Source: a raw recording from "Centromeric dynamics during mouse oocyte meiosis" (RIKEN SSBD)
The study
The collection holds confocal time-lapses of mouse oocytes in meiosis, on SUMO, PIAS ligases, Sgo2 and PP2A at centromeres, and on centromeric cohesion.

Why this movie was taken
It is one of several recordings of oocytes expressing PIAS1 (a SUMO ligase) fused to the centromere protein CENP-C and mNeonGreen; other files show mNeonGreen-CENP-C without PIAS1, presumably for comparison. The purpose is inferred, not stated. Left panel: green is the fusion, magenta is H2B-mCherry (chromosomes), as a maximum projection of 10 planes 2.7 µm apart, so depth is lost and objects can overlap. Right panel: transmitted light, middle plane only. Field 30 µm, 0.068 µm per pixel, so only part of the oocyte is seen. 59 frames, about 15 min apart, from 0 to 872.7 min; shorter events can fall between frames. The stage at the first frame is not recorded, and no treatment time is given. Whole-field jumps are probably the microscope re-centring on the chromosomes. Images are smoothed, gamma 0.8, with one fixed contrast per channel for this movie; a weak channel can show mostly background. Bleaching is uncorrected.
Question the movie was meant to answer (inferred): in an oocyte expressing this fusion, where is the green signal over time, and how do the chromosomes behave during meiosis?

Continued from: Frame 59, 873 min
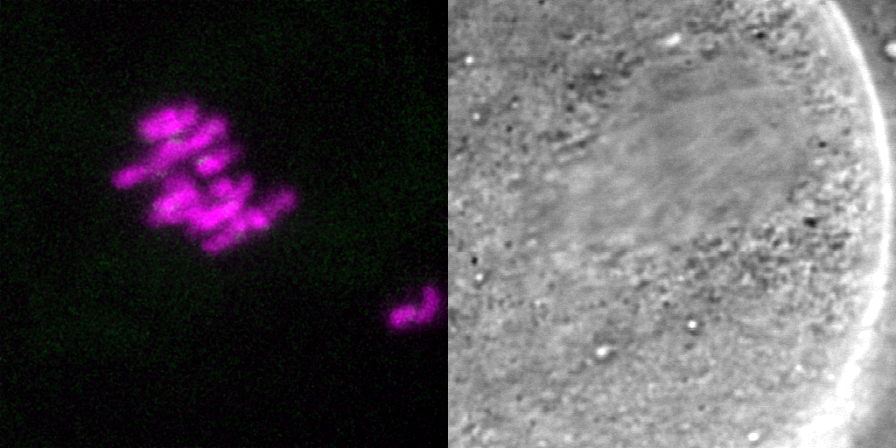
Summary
A mouse oocyte divides twice without intervening DNA replication. Releasing arm cohesin separates homologues first, while protected centromeric cohesion keeps sisters together. This oocyte left prophase I arrest in the first 30 min: its nucleus lost soluble fusion by 15 min, and by 30 min its nucleolus had disappeared and its chromosomes had condensed. Bivalents individualised, formed a probable prometaphase belt by 181 min and were mostly bioriented by 331–391 min, with centromere foci at opposite ends. They narrowed from a band about 11 µm deep at 346 min to a compact plate about 6 µm deep at 406 min, with at least one bivalent still far outside. By 421 min homologues had separated, presumably through separase, and by 451 min a cleft had separated the probable polar body.

The retained chromosomes stayed condensed, dispersed by 512 min and were gathered again, probably by a second spindle. Many appeared V-shaped or two-lobed, as expected of sisters joined at centromeres. From 677 min rings and parallel rods alternated, best explained by spindle rotation. At 873 min an uneven plate crossed a fibrous, granule-poor zone, probably metaphase II, with no second anaphase.

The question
The movie answers this partly. The fusion marks centromere foci and, more weakly, chromatin at 0 min. It coats condensing chromosomes at 30 min, then becomes largely restricted to centromeres by 181 min. A haze returns to chromosomes during anaphase and telophase I and is almost gone by 512 min. Centromere foci fade to about a quarter of their prometaphase contrast by 512 min, then stay weak but distinct to the end.

Chromosome behaviour is clear in outline: condensation, biorientation, a plate with a stray, homologue separation (406–451 min), then gathering in meiosis II (512–873 min). Sister cohesion is less certain because projection hides single chromatids. Two companion oocytes with the fusion also divided, by about 500 min, whereas two with mNeonGreen-CENP-C alone had not entered anaphase by 873 min. With so few oocytes, unknown expression levels and no SUMO readout, this cannot show whether PIAS1 altered any step.

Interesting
1. The fusion coats chromosome arms after envelope breakdown, leaves them during prometaphase I, returns at anaphase I and leaves again by prometaphase II. This tracks the expected fall and rise of Cdk1 activity, which might release a weakly bound pool. Both companion mNeonGreen-CENP-C oocytes show the first coat and its loss, so PIAS1 is not required. The redistribution is clear, its cause a guess. Measure recovery after bleaching with and without Cdk1 inhibition.

2. The oocyte entered anaphase I with a compact plate but at least one stray bivalent; two bodies then lagged through 497 min. Checkpoint tolerance of rare misaligned bivalents is known (PMC3898714), but excess centromeric SUMO could worsen alignment. I am confident of the stray, not of its fate or cause. Deeper imaging with centromere tracking and Mad2 in both groups would test this.

3. Centromere foci end at about a fifth of their prometaphase contrast while H2B remains bright. Two companion fusion oocytes fall at least as far, but two with mNeonGreen-CENP-C keep roughly 60–75% by the same time, and the difference begins before anaphase. If imaging was the same, bleaching alone is unlikely; PIAS1-dependent removal is possible, since excess SUMO after loss of the protease SENP6 strips centromere proteins in human cells (PMC6981222). The controls stayed in meiosis I, so stage is confounded late on. Fix unimaged oocytes at matched stages, quantify the fusion and CENP-A, and compare ligase-dead PIAS1.

